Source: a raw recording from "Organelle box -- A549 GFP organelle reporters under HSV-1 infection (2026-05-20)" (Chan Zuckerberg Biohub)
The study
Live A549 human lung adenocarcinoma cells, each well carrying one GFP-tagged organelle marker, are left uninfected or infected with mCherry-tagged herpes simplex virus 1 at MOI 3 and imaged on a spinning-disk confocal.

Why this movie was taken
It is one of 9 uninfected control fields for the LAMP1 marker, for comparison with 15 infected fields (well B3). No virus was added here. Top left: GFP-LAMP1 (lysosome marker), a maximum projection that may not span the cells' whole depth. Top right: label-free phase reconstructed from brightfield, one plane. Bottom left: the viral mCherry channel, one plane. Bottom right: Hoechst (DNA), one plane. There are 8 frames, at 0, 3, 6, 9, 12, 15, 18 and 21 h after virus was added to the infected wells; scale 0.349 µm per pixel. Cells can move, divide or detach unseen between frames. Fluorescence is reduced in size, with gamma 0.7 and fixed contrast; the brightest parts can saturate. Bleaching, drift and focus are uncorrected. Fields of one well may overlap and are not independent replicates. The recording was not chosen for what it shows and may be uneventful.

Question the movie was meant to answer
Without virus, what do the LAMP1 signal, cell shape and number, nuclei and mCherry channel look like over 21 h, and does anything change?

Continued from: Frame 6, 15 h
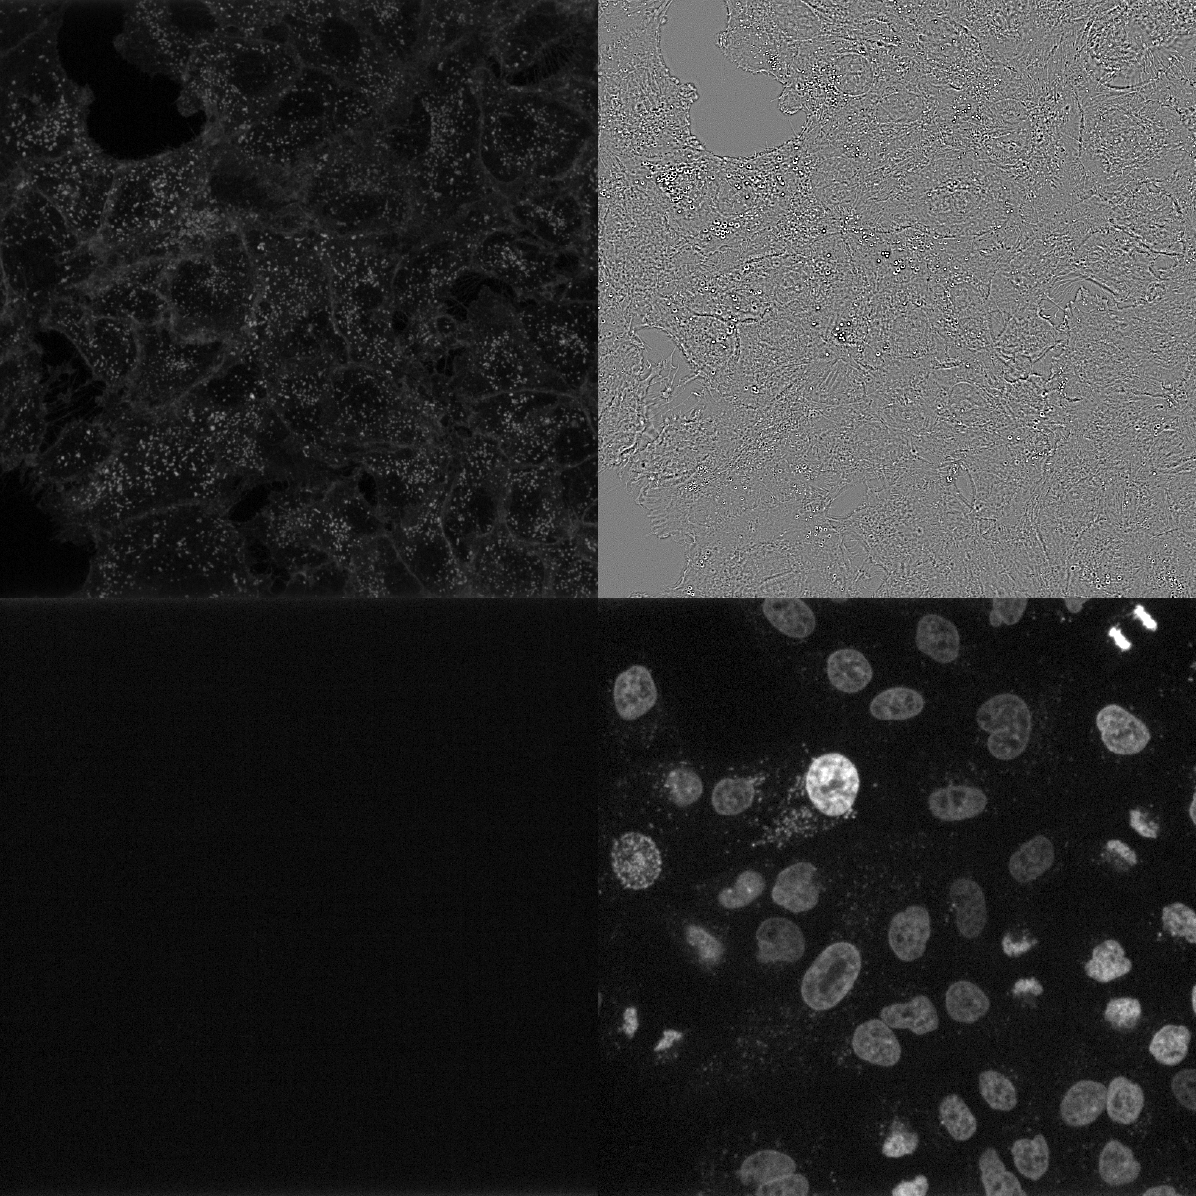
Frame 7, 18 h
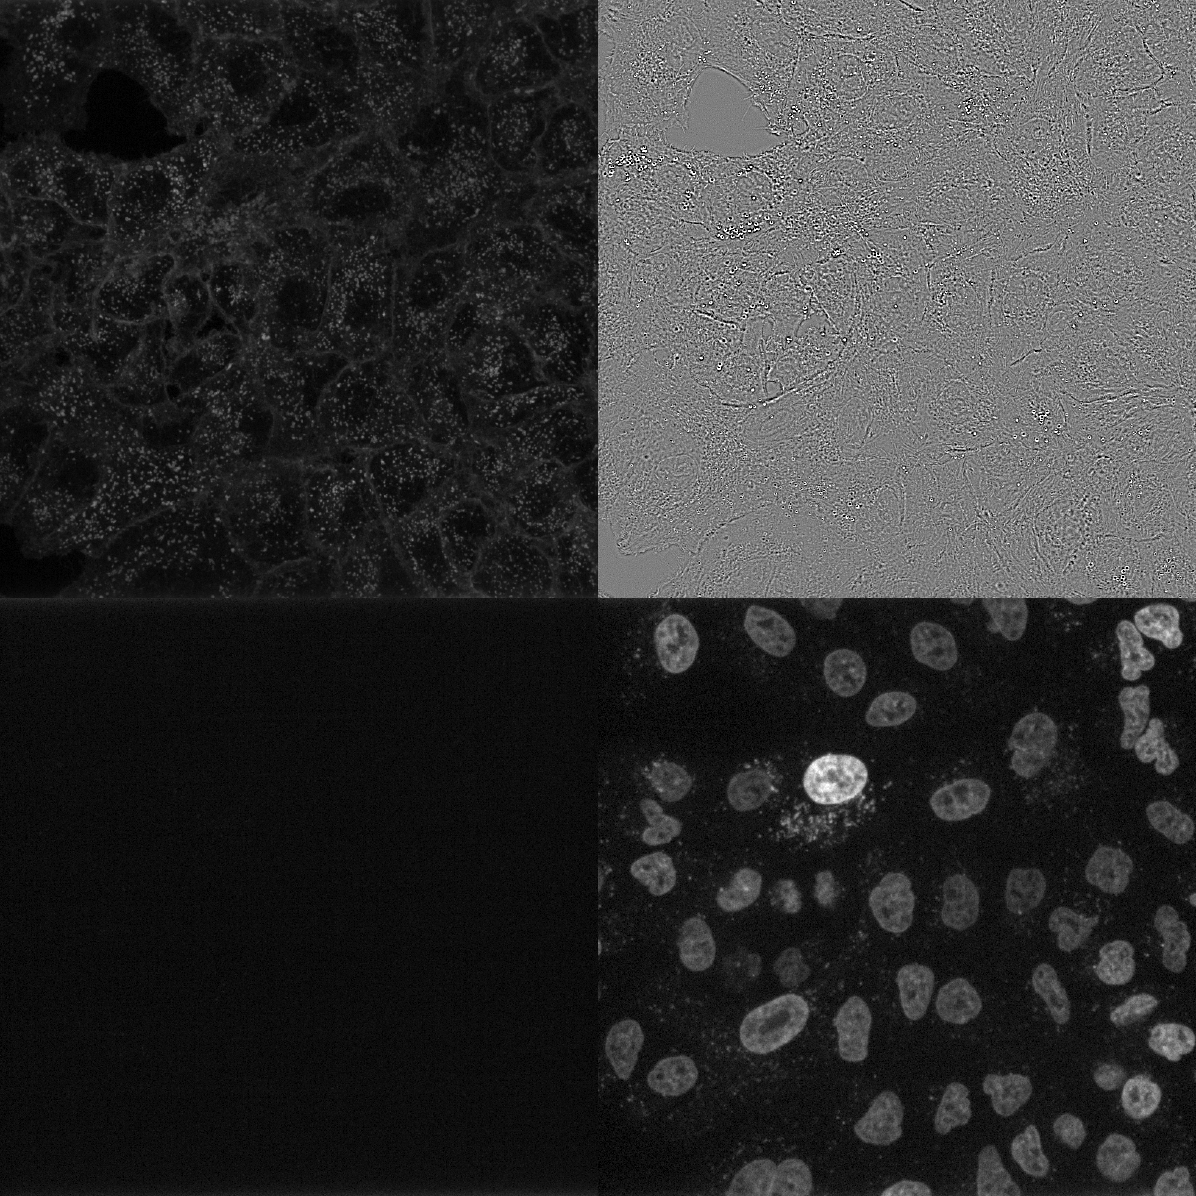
The sheet is finishing its burst of division and sealing behind it. The anaphase plates have become two lobed interphase nuclei, as expected once envelopes reform and chromatin decondenses, and several compact pairs have likewise swollen and smoothed. A nucleus just below the anaphase has been replaced by two more lobed ones. The granular nucleus has given way to a probable daughter pair, supporting prophase. Fresh divisions continue: two neighbouring interior nuclei have each been replaced by two small, dim, blurred ones, whose daughters are probably still rounded above the focal plane, within LAMP1-outlined cells.

As daughters respread, the strand-crossed gaps have closed, supporting mitotic rounding as their cause. Cells have met across the mouth of the upper bay, leaving a smaller enclosed hole, and the lower-corner bare area has shrunk too. LAMP1 puncta remain discrete throughout, and mCherry remains empty: lobed nuclei can follow normal mitosis without HSV-1.

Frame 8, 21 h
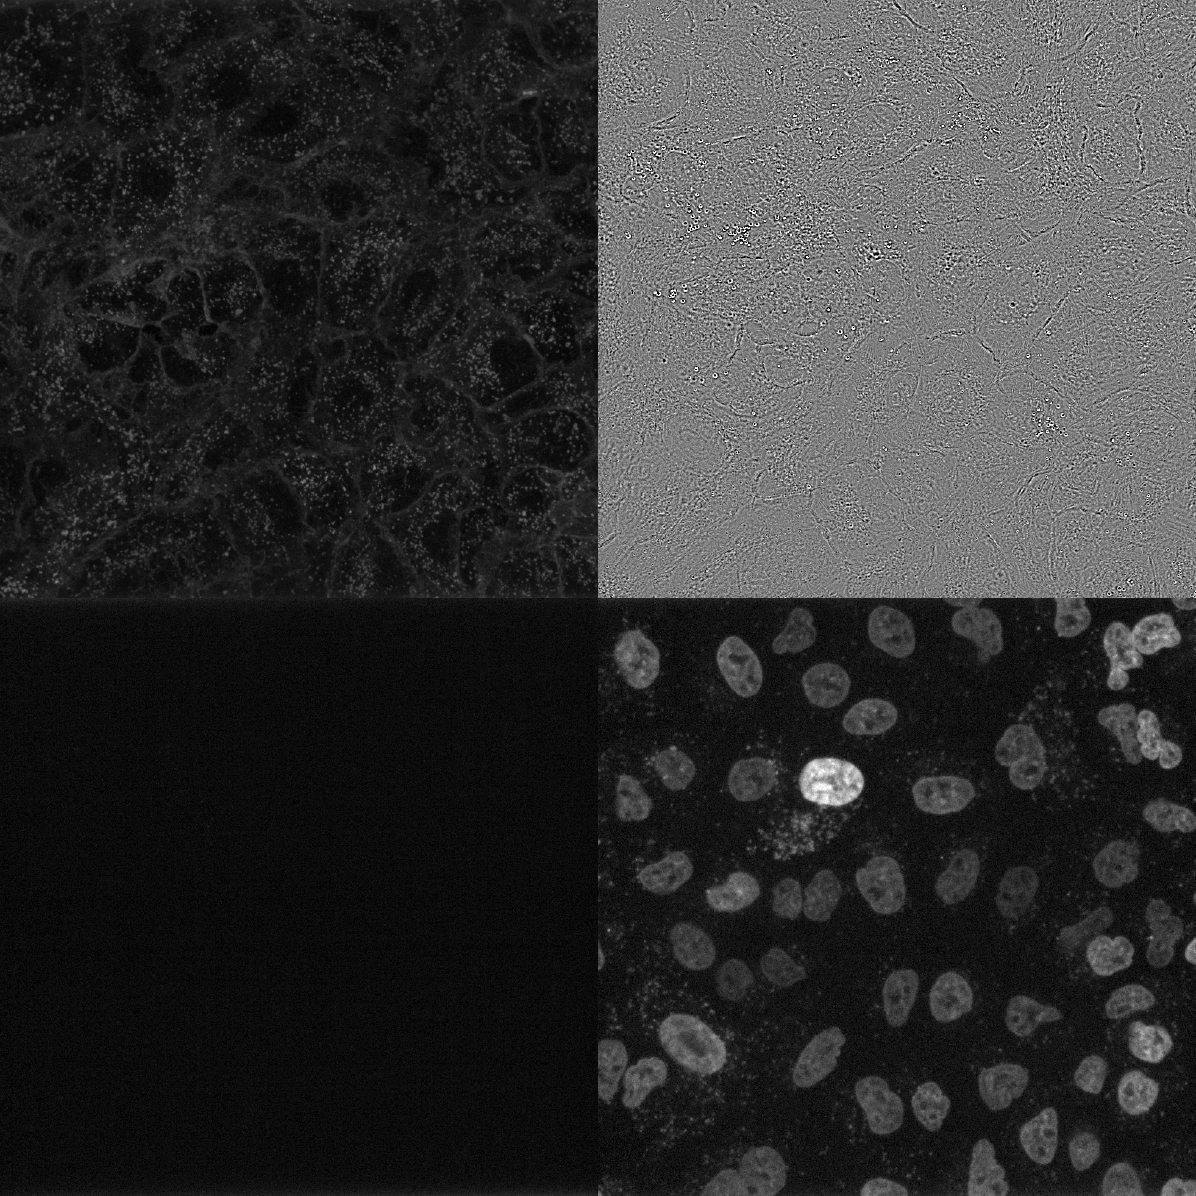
The cells have sealed the last large areas of bare substrate in view, turning an open-edged sheet into an essentially confluent one. The enclosed upper hole and the lower-corner gap now contain phase texture and LAMP1 signal. A nucleus above the hole has shifted toward it, and the large flat cell's nucleus has moved toward the lower corner, so cell crawling and spreading contributed; an actomyosin purse-string may have helped close the hole, but cannot be tested here.

The dim, blurred daughter pairs have become smoother, better-defined interphase nuclei. This supports the earlier reading that they were newly divided and rounded above focus. Two LAMP1-outlined gaps of roughly 10 µm² still lie between these cells, apparently open. No clear mitotic figure is visible, so the division burst has subsided; contact inhibition is possible, but 3 h sampling could miss divisions.

Several nuclei at the crowded edge remain lobed. LAMP1 remains punctate, but its brightest puncta now stand out only about half as strongly as at 0 h, after a decline in every interval; the diffuse signal has hardly changed since 6 h. Bleaching, dilution by growth and division, and, recently, blur from thicker crowded cells or focus could all contribute. mCherry stays empty, so none of this remodelling depends on HSV-1.

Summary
Uninfected A549 cells ran three coupled programmes: lysosomal traffic, spreading and migration, and proliferation. LAMP1 stayed on discrete organelles throughout, which moved with their cells and were present in both daughters after division, while their signal faded steadily.

At 0 h about a quarter of the field was bare substrate, beside rounder cells. By 3–6 h most of these had flattened, gaps were closing, and one edge cell had reached about metaphase (6 h). By 9 h that cell and probably its neighbour had divided, and crawling, probably driven by actin-rich lamellae, had carried margin nuclei outward by about 14 µm in 3 h. At 15 h division peaked: one anaphase and five compact daughter pairs were visible together. Strand-crossed gaps opened beside some dividing cells, probably because mitotic rounding pulled their margins inward, then closed by 18 h as daughters respread. By 21 h the cells were essentially confluent and no clear mitosis remained. Contact inhibition could explain this, but so could sparse sampling. The early suspicion of death in the compact cluster was not borne out.

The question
Without virus, the cells change considerably. LAMP1 remains punctate at 0–21 h, but its puncta dim from the first interval: the brightest lose about half their contrast and the typical ones about a third, while diffuse signal drops about 14%, nearly all by 6 h. Two other fields of this well dim similarly. Up to 12 h puncta width hardly changes, favouring bleaching or dilution over blur; afterwards puncta broaden, so focus or thickness also contributes. Rounder, separate cells become a nearly gapless sheet (bare area about 27% at 0 h, under 1% at 21 h). Nuclei in view rise from about 30 to about 60, through division (6, 9, 12, 15, 18 h) plus probable immigration. Nuclei stay mostly interphase, with transient mitotic figures and persistent lobed forms. mCherry shows no signal suggesting infection in any frame; an infected field measured the same way shows bright signal from 9 h.

The movie answers this clearly for this field's appearance, but only partly for LAMP1 amount, division rate and death, since 3 h gaps, single planes and one field limit those. It cannot say what HSV-1 does.

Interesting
1. One very bright nucleus at the free margin never visibly divides. It is not unique at first: a field-edge nucleus is as bright or brighter at 3–6 h and most likely divides by 12 h, and another large bright one is in anaphase at 15 h, so only afterwards does it stand far apart. Hoechst specks beside it change sides. High DNA content or G2 arrest, or greater dye retention, could explain the brightness. The specks probably mark lysosomes: across the field 74–87% lie on LAMP1 puncta, against 15–23% at offset positions. The persistence is clear, its cause speculative. Calibrated DNA content, cyclin B1, efflux inhibitors and LysoTracker would test them.

2. The large flat cell has coarse LAMP1 puncta and an apparently undivided nucleus of about 400–470 µm², about twice the field's median, that travels about 70 µm toward the lower corner by 21 h. It could be senescent or polyploid. Its identity across frames is likely, senescence only a guess. p21, SA-β-galactosidase, EdU and DNA content would distinguish these.

3. Divisions cluster at 15 h, then no mitotic figure is clear at confluence. Two other fields of the well weaken both simple explanations: one has its burst at 9 h, arguing against well-wide synchrony, and the other, almost gapless by 9 h, still has metaphases at 12 and 18 h, so closing the sheet does not stop division. Chance or local synchrony remain. I am confident of the cluster, not the cause. A FUCCI reporter with 5–10 min imaging across replicate wells and seeding densities would test it. A Hoechst-free control is needed, because Hoechst can inhibit proliferation at tens of nanomolar (PMC11468280).

